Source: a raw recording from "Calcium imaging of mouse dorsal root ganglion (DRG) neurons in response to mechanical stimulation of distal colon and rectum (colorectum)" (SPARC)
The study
The authors remove mouse colorectum with its spinal nerves and dorsal root ganglia (DRG, T12 to S1), keep them in 32–34°C Krebs solution, stimulate the colorectum mechanically and then chemically, and map which DRG neurons respond.

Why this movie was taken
It is one of many recordings collected to characterise colorectal sensory neurons and locate them in the ganglia. This is the L6 DRG of a male mouse, 26.4 weeks, zymosan group (not explained in the record). The stimulus, inferred from the file name, is probably graded distension (15 to 60 mmHg); onset times are not recorded. VGLUT2 neurons express GCaMP6f (brighter when calcium rises); only a small share of a ganglion's neurons serve the colon. Top: widefield fluorescence, reduced in size. Bottom: same field, aligned and lightly smoothed, showing local rise over baseline relative to surroundings (black none, white 4%). It hides field-wide changes; focus shifts, movement or debris can light it up, and rings or crescents during shifts are probably dust. 175 frames over about 35 s (timed from this mouse's other recordings), one in 12 kept, so brief events can be missed. Scale not recorded. Not chosen for its content; it may be uneventful.

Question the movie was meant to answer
Do any neurons in this ganglion change calcium during colorectal distension, and if so where and when?

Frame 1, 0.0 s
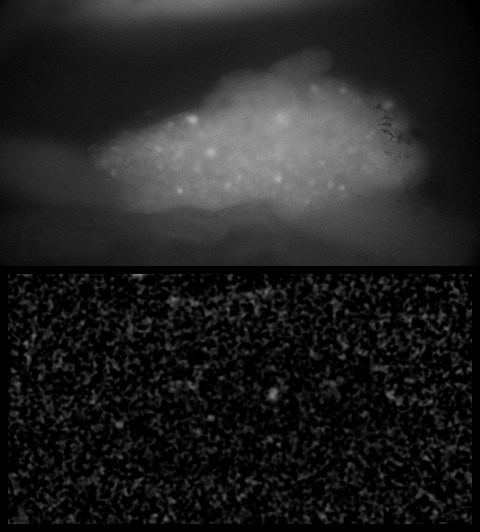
The L6 ganglion holds the cell bodies of sensory neurons that report from the periphery to the spinal cord. Each is pseudounipolar, with one branch running to a target such as the colorectum and the other into the cord, and satellite glia wrap the soma. In other work, distension opens mechanosensitive channels in colonic endings. Spikes then travel toward the cord and invade the soma, where voltage-gated channels admit calcium that GCaMP6f reports. Lumbosacral ganglia such as L6 supply the colon largely through the pelvic nerve, so graded distension should recruit only a scattered few of these neurons, with low-threshold afferents firing before high-threshold ones.

For now the ganglion looks mostly quiet. A handful of somata stand out against a diffuse glow from crowded and deeper VGLUT2 neurons, but their steady brightness could mean more indicator or higher resting calcium, not firing. The change map is nearly all noise, apart from one weak spot in mid-ganglion, at the edge of a blurred, probably deep, bright soma. That could be a small calcium elevation, ongoing or decaying, or a slight focus shift beside a bright cell. Whether it fades, holds or grows should help decide. Nothing yet can be tied to distension.

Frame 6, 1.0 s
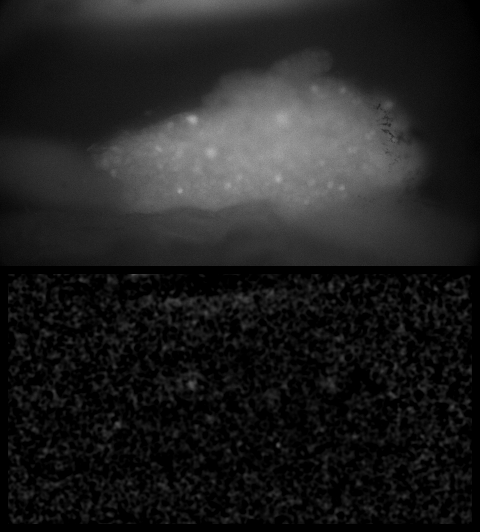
The ganglion still shows no clear recruitment of neurons. The weak mid-ganglion signal held for about 0.4 s, then faded and is essentially gone by 1.0 s. That argues against a sustained response. If it was calcium, it was the end of a small event, with pumps and exchangers clearing the ion and GCaMP6f releasing it. GCaMP6f is fast enough to follow such a decline, but the signal sat at the edge of a blurred soma, so a slight focus drift remains as likely.

As it faded, a bright soma on the ganglion's upper margin became slightly more visible in the change map, from about 0.6 s. A few spikes could admit that much calcium, but in so bright a cell a tiny displacement would look similar. A third faint patch, toward the debris-covered end, came and went beside a dark area, a pairing that suggests movement. A continued rise confined to the marginal soma would favour firing; distension cannot yet be implicated.

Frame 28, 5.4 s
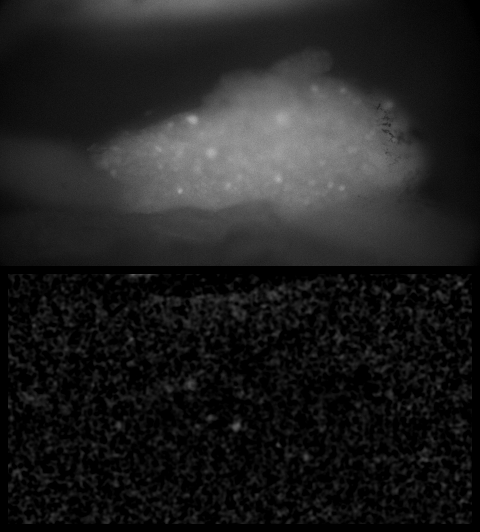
One neuron near the lower margin has probably just fired, the first clear event of the recording. Its site is at baseline until 4.6 s, rises about 4% within 0.2 s, is most distinct in the change map near 5.0 s and is already weak by 5.4 s. So fast a rise in one compact, soma-sized spot suits a brief spike burst that admits calcium through voltage-gated channels, and so quick a fall suits pumps and exchangers clearing it while GCaMP6f releases it. Its bright neighbours stay flat, which argues against displacement.

A dim cell in the central ganglion, next to a bright soma, shows a weaker but longer rise. It is faint from about 2.4 s, clearer by 4.0 s and still present at 5.4 s. About three seconds of wavering elevation would fit scattered spikes, with calcium entering the soma about as fast as it is cleared. The change is only a percent or two, perhaps because out-of-focus glow dilutes it.

The marginal soma has not continued to rise, which weakens the case that it is firing. The two events differ in onset and time course, so they look like independent, perhaps spontaneous, activity; neither can be tied to distension.

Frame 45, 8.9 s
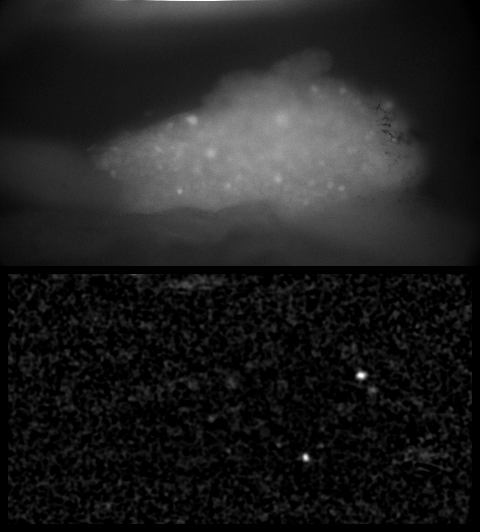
A group of neurons has probably begun firing together, the clearest sign of activity so far. From 6.8 to 7.2 s three compact spots appear along the upper side of the ganglion: one near the upper lobe and two neighbours toward the debris-covered end. No rings or crescents accompany them, so calcium entry is likelier than movement. The upper-lobe cell is brief, largely gone by 8.0 s. Of the two neighbours, one leads, up 3 to 4% by 7.6 to 8.0 s, then fades slowly. The other starts near 3%, then climbs sharply after 8.2 s to about 7% by 8.9 s, as expected if its spike rate increases.

The lower-margin neuron fires again, nothing convincing at 8.2 s and strong by 8.9 s. It had already burst near 4.8 s on its own, and now starts more than a second after the upper group, so it probably does not share that group's drive.

The central candidate was gone by 6.0 s. Near-simultaneous onset in separated upper cells suggests a common drive such as a distension step, though tissue entering the field's edge shows that the preparation begins to move too. A slow decay would support calcium.

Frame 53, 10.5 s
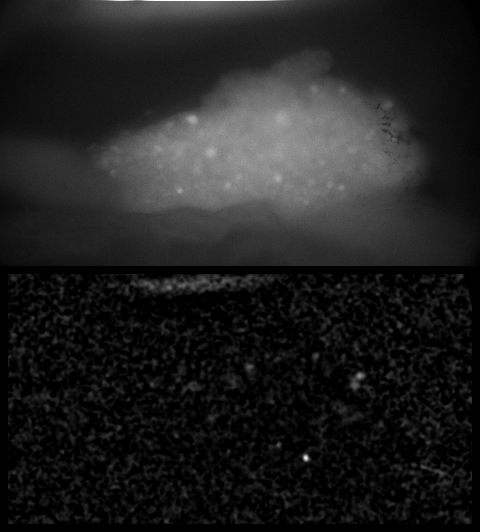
The lower-margin neuron is recovering from a burst, while the one toward the debris-covered end fires for longer before it too begins to fall. The lower-margin cell peaks near 9.3 s, about 15% above baseline, then declines smoothly and has lost most of its rise by 10.5 s while staying clear. A steep rise and a fall with a time constant near one second suit a burst that stops while pumps and exchangers clear calcium and GCaMP6f releases it. In a similar preparation GCaMP6f in these somata returns to baseline in 1 to 2 s (PMC6513768).

The upper cell holds a plateau from 8.9 to about 10.1 s, then loses about half its signal by 10.5 s. A plateau implies continued spiking, with calcium entry near clearance, and the later drop a pause or slowing. Such different courses argue against a shared shift, which should have moved both together.

Beside the upper cell, the earlier weak neighbour fades while another patch emerges from about 9.7 s. It could be a third neuron, but movement continues at the field's edges. A faint mid-ganglion spot is equally uncertain.

The plateau would fit an afferent held under stretch and the lower-margin transient a spontaneous burst; without onset times, neither can be proved.

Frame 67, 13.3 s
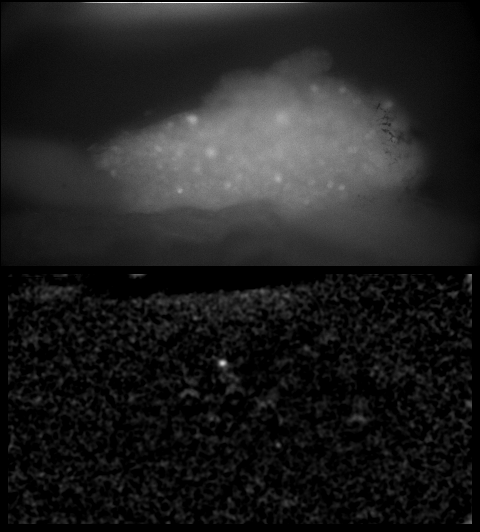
A new neuron has probably begun firing near the ganglion's upper margin, between the bright marginal soma and the large mid-ganglion one, just as the earlier cells finish recovering. It shows nothing convincing at 12.3 s, is clear by 12.9 s and stronger at 13.3 s, in a place where no distinct soma stands out at rest. That fits a burst admitting calcium into a dim or deeper cell. The preparation shifts at 13.3 s, with crescents appearing elsewhere, so part of the latest increase could be displacement, but the compact rise began before them.

The neuron toward the debris-covered end first recovers: its signal doubles from about 2.6% at 10.7 s to 5.3% at 11.1 s, which suggests renewed spiking, then is lost between 11.5 and 12.1 s. Its whole bout has thus lasted nearly five seconds, close to the 5 s pressure steps of a published protocol in this kind of preparation (PMC6513768). The patch beside it fades instead, so it remains doubtful as a third neuron.

The lower-margin neuron fades steadily and is almost at baseline by 11.9 s, as calcium clearance would produce. The ganglion was nearly quiet around 12.3 s. The new cell starts in that pause, so a different drive, or spontaneous firing, is likely for it.

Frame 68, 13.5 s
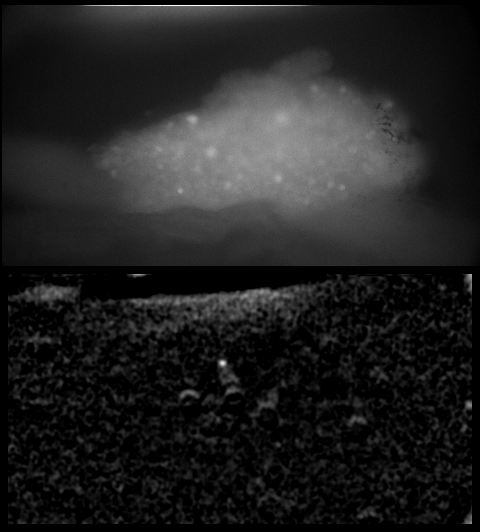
The upper-margin neuron is probably still holding raised calcium. Its compact signal stays in place at about the same strength from 13.3 to 13.5 s, as expected if spiking continues or has only just stopped, since GCaMP6f and calcium clearance need longer than 0.2 s to bring the signal down.

The preparation is clearly moving over the same interval. The crescents lower in the ganglion sharpen, probably from dust, and tissue outside it brightens broadly along the field's edge. The neuron's signal does not grow with them and has no dark partner, which supports calcium over displacement. The diffuse streak between it and the nearest crescent strengthens with the shift, so it is not good evidence of a second cell.

The bright soma in the lower ganglion shows only a faint flicker, and no other neuron has convincingly joined. The movement could come from the colorectum pulling on its nerve during distension or contraction, but that is a guess. A slow decay after the tissue settles would confirm the burst.

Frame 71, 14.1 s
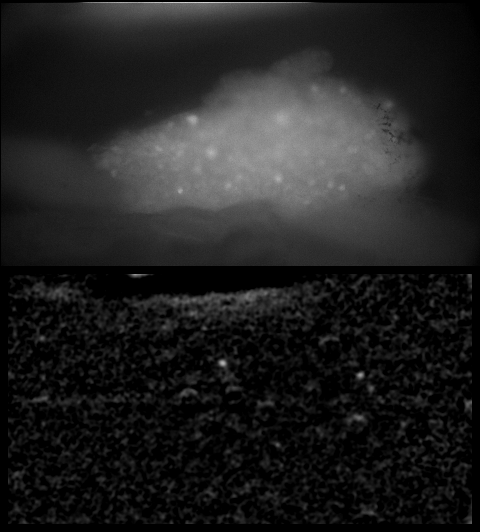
A neuron toward the debris-covered end has probably begun firing again. Its site is at noise level at 13.5 s, shows a weak rise at 13.7 to 13.9 s and stands out as a compact, soma-sized signal at 14.1 s with a weaker spot beside it. The place is that of the cell that fired until about 11.9 s, so the same neuron is probably active again after a pause of nearly two seconds. The rise is progressive over about half a second, as expected while spikes admit calcium faster than it is cleared. It comes while the tissue is settling, which favours calcium over displacement.

The upper-margin neuron is beginning to recover. Its signal dims only modestly by 14.1 s, while the crescents and the streak beside it fade more. That separation strengthens the calcium reading, with clearance starting to outpace entry. The crescent-like patch below the newly active cell was already present during the shift and is probably dust.

A repeated bout at the same site would fit renewed distension or spontaneous firing.

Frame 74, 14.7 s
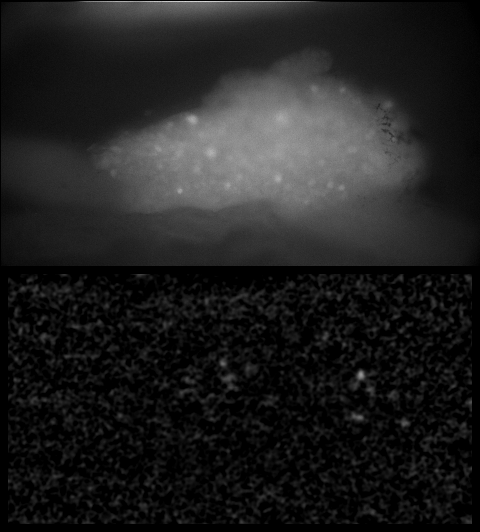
The upper-margin neuron is now clearly recovering, while the neuron toward the debris-covered end still holds raised calcium. The first stays fairly strong to 14.3 s, then fades and is faint by 14.7 s. After more than a second of elevation, this gradual fall fits spiking that has slowed or stopped, with calcium being cleared. The second has now been clearly raised for about 0.6 s, strongest near 14.3 s and little changed by 14.7 s. Its opposite course while the tissue settles argues against a shared shift and suggests spiking continues or has only just stopped.

The patch below that second cell persists as the other crescents fade, but it follows the rim of a ring and the ganglion has not yet fully returned to its earlier position, so dust remains the better reading. A weak spot nearer the ganglion's end appears from about 14.3 s, but debris lies close by. The streak below the upper-margin cell also lingers faintly, without a clear soma shape.

Staggered timing fits afferents with different thresholds, or independent spontaneous bursts.

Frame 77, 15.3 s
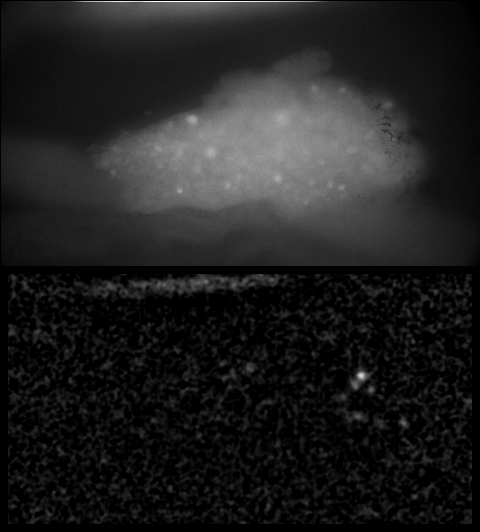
The neuron toward the debris-covered end is still taking in calcium about as fast as it clears it, so it is probably still firing more than a second after onset. Its signal climbs from 14.7 to 15.1 s and holds at 15.3 s, like the plateau this site showed near 9 s. Smaller spots beside it also strengthen, one most clearly by 15.3 s. They could be neighbouring neurons joining, or light from one cell scattered by overlying tissue. Brightening at the field's edge at 15.3 s shows movement has resumed, but the main rise came before it.

The upper-margin neuron is almost back to baseline by 15.3 s, completing its recovery. Between it and the large mid-ganglion soma, a soft, round patch strengthens by 14.9 s and remains as that neuron fades. The same place glowed faintly near 10 s, again while the debris-end cell was active and without crescents nearby, so it may be a deeper neuron with a small calcium rise.

The patch below the active group, probably dust, and the spot near the debris persist without clear growth. Sustained firing would suit a slowly adapting afferent under maintained distension, but ongoing spontaneous discharge fits too.

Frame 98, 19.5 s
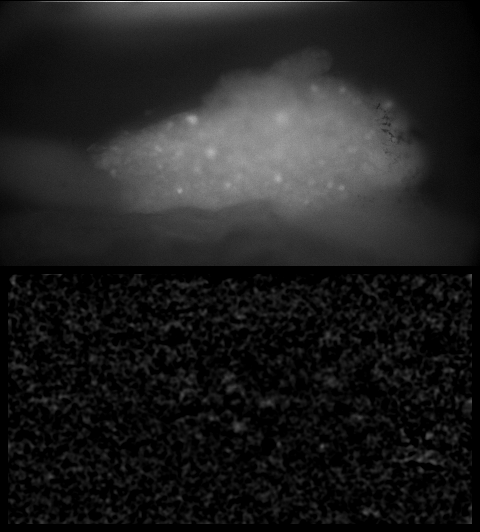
The neuron toward the debris-covered end has stopped or greatly slowed its firing after a second bout of nearly five seconds, about as long as its first. Its signal stays high until 17.7 s with a modest dip near 16.7 s, is falling by 18.1 s and is gone by 18.9 s, as expected when calcium clearance overtakes entry. The field's edge stays bright through 18.9 s, so tissue movement does not explain the loss. One small neighbour strengthens by 17.3 s and outlasts the main cell's peak, which makes it more likely a separate neuron than scattered light.

A cell near the upper lobe joins weakly from about 15.7 s, is clearest from 17.5 to 18.3 s, and falls with the main cell, as a shared drive would produce. Another, beside a bright central soma, lasts from 17.3 s to 19.5 s, in the place of the central candidate. A compact spot near the lower margin, beside the cell that fired earlier there, peaks at 18.9 s and is weak by 19.5 s. The soft mid-ganglion patch has faded.

Two bouts of similar length at one site would fit an afferent driven by successive distension steps, but long spontaneous bursts would look the same.

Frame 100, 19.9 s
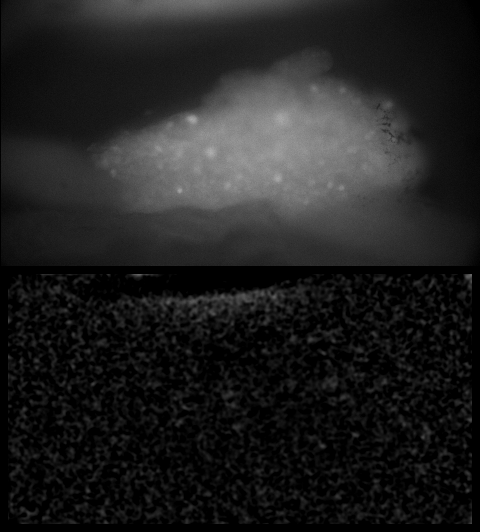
The ganglion is falling quiet, and no neuron starts a convincing response in this interval. The central candidate beside the bright soma is still visible at 19.5 s, weaker at 19.7 s and barely above noise by 19.9 s. On its own, that decline would fit calcium being cleared after a few spikes.

However, two or three other weak patches around the same central region fade with it, mostly between 19.7 and 19.9 s, just as the preparation shifts. Separate neurons would seldom stop and recover in such close step, so my suggestion that the central candidate had become active again is now less secure. Small displacement or focus change explains the shared loss at least as well.

The broad band that appears by 19.7 s lies outside the ganglion, beside other tissue, so it reflects movement and not neuronal calcium. The streak at the ganglion's lower edge toward the debris fades over the same interval, again pointing to movement. Neither the quiet nor the shift identifies a change in distension pressure.

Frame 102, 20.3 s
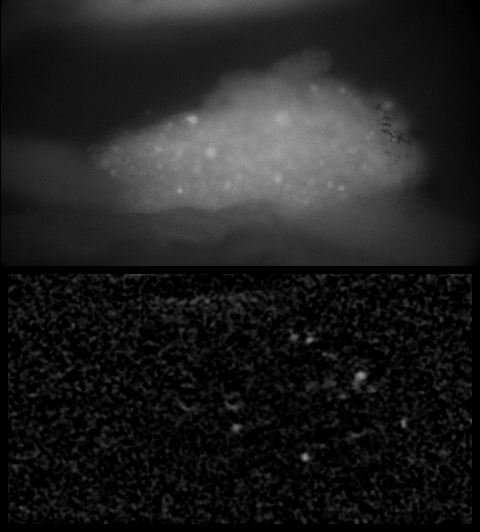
At least four neurons have probably begun firing almost together, ending the quiet. One lies toward the debris-covered end, two form a close pair near the upper lobe, and one lies near the lower margin. All are weak at 20.1 s or earlier and compact by 20.3 s, up roughly 3 to 4%, as expected if spikes admit calcium faster than it is cleared. The debris-end site is the one active near 9 and 14 s, so the same cell is probably starting a third bout, and one of the pair was weakly active near 17.5 s. The lower-margin cell fired near 4.8 s without the others, so its part in this shared onset may be coincidence.

A spot in the central ganglion also reappears by 20.1 s, in the place of the central candidate. Another small spot lies close to debris.

Caution is needed because the tissue is shifting back: the band outside the ganglion fades as two crescents, probably dust, appear. Such shared onset would fit colonic afferents driven by one distension step or contraction, but displacement could also produce it. Gradual decay after the tissue settles, at different rates, would favour calcium.

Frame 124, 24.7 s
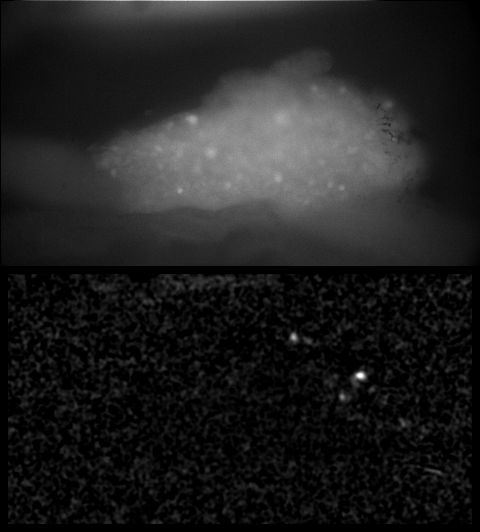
Two neurons are now firing for seconds, the strongest evidence yet of sustained activity in this ganglion. The one toward the debris-covered end climbs steeply to 21.1 s, averages about 9% above baseline, twice the level of its bout near 16 s, and remains strong at 24.7 s. Near the upper lobe, one cell of the close pair also rises sharply by 21.1 s, to about 8%. It stays raised, with modest fluctuation, and is weaker by 24.7 s, while its partner is raised only weakly. Repeated spikes probably keep calcium entry near the rate of clearance in both, and the larger rises suggest faster firing than before.

The crescents persist to 23.9 s and vanish by 24.7 s, yet both neurons stay visible, which strongly supports calcium over displacement. A smaller neighbour of the first cell is also clear at 24.7 s.

The lower-margin spot is gone by 21.1 s and the central one by 21.7 s, so any firing there was brief. Stronger sustained firing would fit slowly adapting afferents under a higher pressure. The brief cells may be rapidly adapting, but the lower-margin cell's earlier isolated burst makes spontaneous firing likelier for it.

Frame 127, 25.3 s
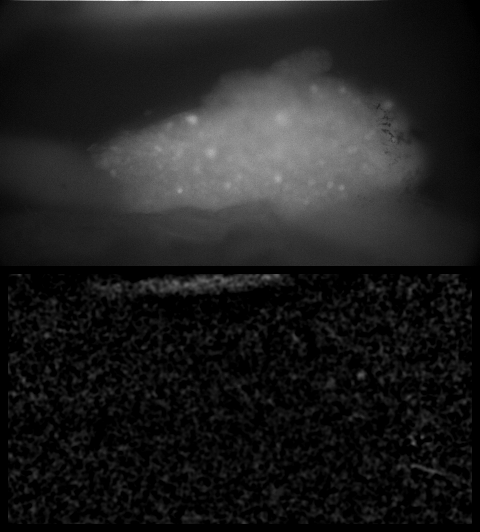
The sustained responses are ending: at least two, probably three, neurons lose their calcium signal together within about 0.6 s. The cell toward the debris-covered end dims at every step and is only faint by 25.3 s. The neuron near the upper lobe sinks almost into noise, and the smaller neighbour is gone. A stepwise fall after seconds of elevation would fit spiking that stops or slows sharply, letting calcium clearance take over. A shared stop could mean that the colorectum was unloaded or relaxed, removing a common drive.

The fall has a time constant near half a second. That is quicker than the lower-margin cell's decay after 9 s, but no quicker than this same neuron's fall near 11.7 s, so it need not be forced by focus change.

Movement remains a rival. The band outside the ganglion returns by 24.9 s, and the upper-lobe signal shrinks to a thin streak. But the crescents had already gone at 24.7 s while these cells were still bright, so the firing outlasted the displacement. A distended gut pulling on its nerve could drive both, with the somata recovering more slowly than the tissue moves back.

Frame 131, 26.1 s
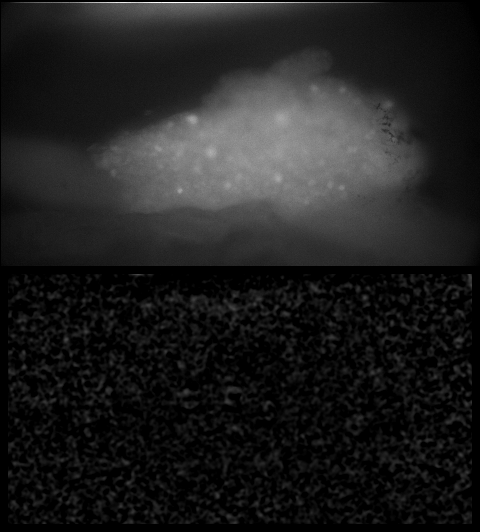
The ganglion has gone quiet: the neurons that had been firing for seconds have returned to baseline and no new one has convincingly started. The cell toward the debris-covered end, already faint at 25.3 s, is barely above noise at 25.5 s and gone by 25.7 s. The upper-lobe neuron also stays lost in noise. Calcium pumps and exchangers have probably finished restoring resting levels after spiking stopped.

The band outside the ganglion holds to 25.7 s, then weakens and is almost gone by 26.1 s as the tissue shifts again, yet neither neuron reappears. If displacement alone had hidden them, some signal might have returned, so this modestly favours a true end to firing, though the tissue need not be back in the same focal plane.

Faint arcs at 26.1 s, below the bright marginal soma and nearer mid-ganglion, appear with the shift and are probably displacement or dust. A shared quiet would fit unloading of the colorectum, but also a pause in spontaneous discharge.

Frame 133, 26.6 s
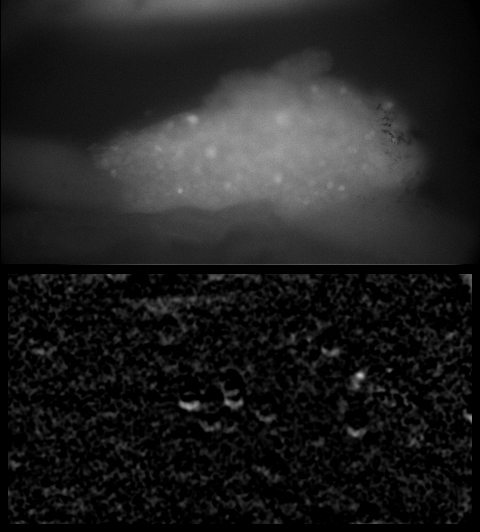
A neuron toward the debris-covered end has probably begun firing again, less than a second after the ganglion fell quiet. Its site is at noise level at 26.1 s, shows a weak patch at 26.4 s and a brighter, compact core by 26.6 s. That would fit renewed spikes admitting calcium faster than it is cleared, in the place of the cell that fired from 20.1 s.

The preparation shifted just as this began. Several crescents with dark partners appear across mid-ganglion, and another lies below the active group; all are probably displaced dust. A further crescent lies near the upper lobe, but beside the close pair and not on it. The pair itself shows only a weak rise so far, too small to say that either cell is firing.

Similar shifts accompanied activity near 13.3 and 20.3 s. A filling or contracting colorectum that pulls on the nerve could drive both firing and movement, but displacement alone remains possible until this signal outlasts the shift.

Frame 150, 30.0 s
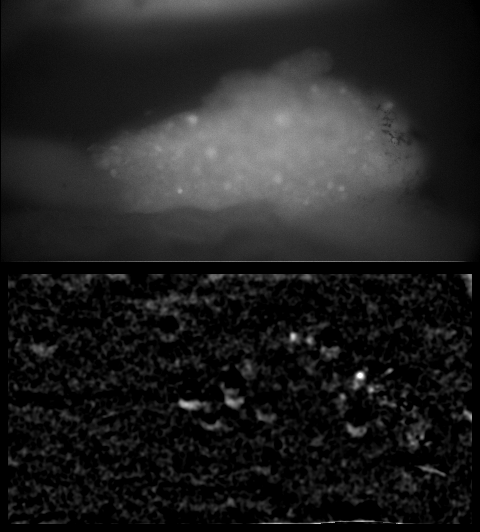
Several L6 neurons are now firing together, and the evidence for calcium is the strongest so far. The neuron toward the debris-covered end rises steeply by 27.2 s and stays high for nearly three seconds, about 9% above baseline, so repeated spikes probably keep calcium entry close to clearance. Two small neighbours stay raised beside it, though scattered light remains possible.

Near the upper lobe, one cell of the close pair rises sharply by 27.8 s, dims by 28.8 s and partly recovers by 30.0 s. Its partner, faint at 28.2 s, is strongest at 29.6 s. Such independent changes suggest two neurons with separate bursts.

The crescents hold almost steady throughout, so a fixed displacement cannot explain these changes, although movement continues near the debris. The ganglion is also softer now, and several sharp, bright somata lose about 3 to 5% of their contrast. Defocus dims those cells while the firing ones brighten, so it cannot produce the responses.

The same sites being active again, about six seconds after their last onset, suits afferents repeatedly driven by distension or contraction, but recurrent spontaneous bursts still fit.

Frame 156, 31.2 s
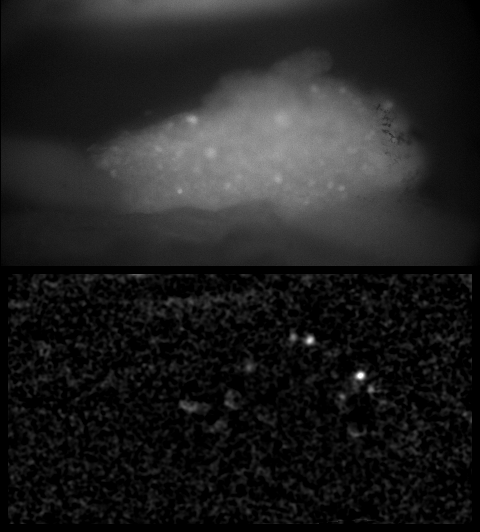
At least three L6 neurons are still firing, and the close pair near the upper lobe now trades dominance, as expected of two cells with separate spike trains. The cell farther from the debris is the stronger at 30.0 s, the two are nearly matched by 30.6 to 30.8 s, and its partner is clearly stronger by 31.2 s. Calcium entry probably outpaces clearance in one while spiking slows in the other. The neuron toward the debris-covered end stays high throughout, so its discharge has probably now lasted nearly five seconds, and two small neighbours remain faintly raised.

The crescents fade abruptly between 31.0 and 31.2 s as the tissue shifts, yet these cells persist and one even rises, so displacement is a poor explanation for them. The patch below the active group fades with the crescents, as dust would. A soft mid-ganglion spot outlasts the shift and may be a deeper neuron.

Sustained firing fits slowly adapting afferents under distension, though spontaneous discharge cannot be excluded.

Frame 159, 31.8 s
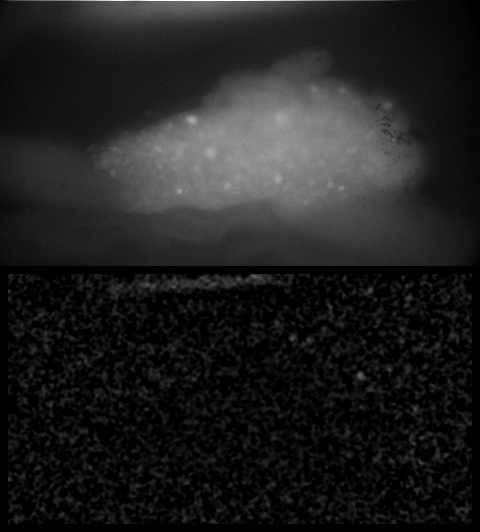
At least three L6 neurons have probably stopped firing or slowed sharply together, ending about five seconds of activity. The neuron toward the debris-covered end and the stronger cell of the upper-lobe pair fall at each step from 31.4 s and are only faint by 31.8 s. The weaker cell of the pair dims less, and the small neighbours are largely lost. This is how somata should look once calcium clearance overtakes entry, and the time constant, just under half a second, is like this neuron's earlier falls. The soft mid-ganglion spot fades with them; it has been raised in each of this neuron's bouts, so a deeper neuron there remains plausible.

The tissue moves too, brightening along the field's edge by 31.8 s, so focus change may contribute.

Activity toward the debris-covered end has now come in four bouts, starting near 7, 14, 20 and 26.4 s and each lasting about 4.5 to 5.6 s, with the last two about twice as strong as the second. Four steps of 5 s at 15, 30, 45 and 60 mmHg are a published protocol for this preparation (PMC6513768), so graded distension is the best explanation. Rhythmic contractions remain possible, since no pressure record confirms it.

